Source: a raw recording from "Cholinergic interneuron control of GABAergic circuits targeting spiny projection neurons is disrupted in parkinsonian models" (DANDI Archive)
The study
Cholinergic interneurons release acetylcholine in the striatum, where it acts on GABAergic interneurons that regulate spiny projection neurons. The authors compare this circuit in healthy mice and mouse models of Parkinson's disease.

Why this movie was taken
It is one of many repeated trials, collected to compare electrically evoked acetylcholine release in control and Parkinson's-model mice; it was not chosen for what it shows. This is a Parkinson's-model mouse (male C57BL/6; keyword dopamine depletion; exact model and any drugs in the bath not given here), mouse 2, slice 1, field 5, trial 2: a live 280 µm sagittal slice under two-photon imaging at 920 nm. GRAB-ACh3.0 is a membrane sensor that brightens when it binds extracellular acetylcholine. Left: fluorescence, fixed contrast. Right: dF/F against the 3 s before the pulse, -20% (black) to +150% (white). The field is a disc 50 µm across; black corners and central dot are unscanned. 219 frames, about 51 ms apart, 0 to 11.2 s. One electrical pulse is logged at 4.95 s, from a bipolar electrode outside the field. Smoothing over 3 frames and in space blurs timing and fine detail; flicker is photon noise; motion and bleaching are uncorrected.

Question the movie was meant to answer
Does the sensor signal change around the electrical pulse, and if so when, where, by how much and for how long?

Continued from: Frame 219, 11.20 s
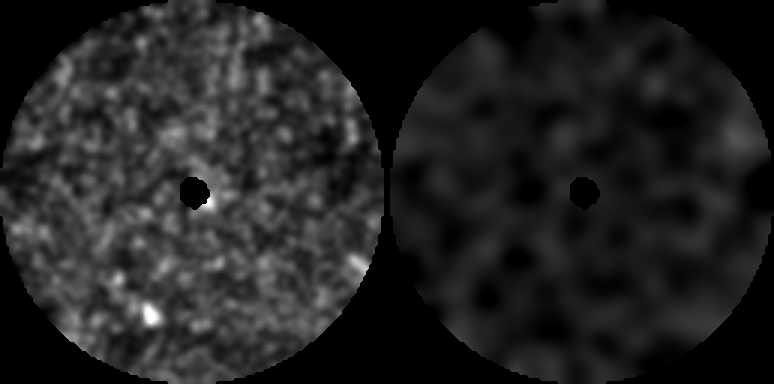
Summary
Cholinergic interneuron axons branch densely through the striatum, and their acetylcholine acts on GABAergic interneurons, which in turn inhibit spiny projection neurons. Acetylcholinesterase and diffusion remove it. In this Parkinson's-model slice, GRAB-ACh3.0 drifted down by about 8% over the first seconds, probably through bleaching, and showed no release distinguishable from photon noise until about 4.8 s. Around the 4.95 s pulse the neuropil brightened broadly, averaging about 60% above baseline at 5.03-5.09 s, with the middle half of the field at 45-75%. The pulse probably fired many cholinergic axons together, directly or through other local fibres. Several pockets responded little, probably cell bodies, vessels or fibre bundles with little sensor. The signal was falling by 5.14 s, had halved by about 5.34 s, and was within noise by about 6.5-6.7 s. Clearance and sensor unbinding probably both shaped that fall, so free acetylcholine could have cleared sooner. To 11.2 s the patch showed no second wave and no sharp dip, only a shared offset of up to about 4% that continued drift can explain. Steady acetylcholine tone remained invisible throughout.

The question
Yes, the signal changes around the pulse, and this trial answers the question clearly for amount and duration, and to about one frame for onset, but only partly for fine location. A weak rise at 4.88 s and a stronger one at 4.93 s carry labels before the logged pulse. The 4.93 s frame lasts long enough to include the pulse, however, and three-frame smoothing spreads its rise backward. The rise is unmistakable by 4.98 s, peaks at 5.03-5.09 s at about 60% on average, halves by 5.34 s and is gone about 1.5-1.8 s after the pulse. It spans most of the neuropil, sparing low-response pockets (5.24 s). The early centre-to-edge difference is probably scan order, since other fields repeat it. One trial cannot compare Parkinson's-model with control release, and even Parkinson's-model fields differ severalfold less in peak (about 60-75%) than in half-time (about 0.16-0.4 s).

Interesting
1. Some low-response pockets, such as one below the centre at 5.24 s, were inconspicuous at rest and emerged as the neuropil brightened. They may be cell bodies whose resting light comes from autofluorescence or sensor inside the cell. Confidence: moderate that they respond less, low on identity. Test: a cell-fill or nuclear dye, and saturating acetylcholine to reveal working sensor.

2. The decay here had a fitted half-time near 0.24 s, against about 0.16 s in another field of the same slice. Sensor unbinding alone therefore probably does not set the pace; local clearance or longer release may differ between fields. One patch beside the large edge pocket stayed at about twice the field average until 5.45 s. Confidence: high in the pace, low in the cause. Test: partially block acetylcholinesterase, which lengthens this sensor's response in other striatal slices [PMC13449880], repeat trials in both fields, and compare a faster sensor.

3. No sharp dip followed the transient. Resting tone may be low, dopamine loss may weaken a pause, or a small dip may be lost in noise or bleaching. Confidence: moderate against a large dip, low on the cause. Test: average trials with no-pulse controls, measure tone by adding acetylcholinesterase, and record cholinergic firing with and without D2 block in both groups.

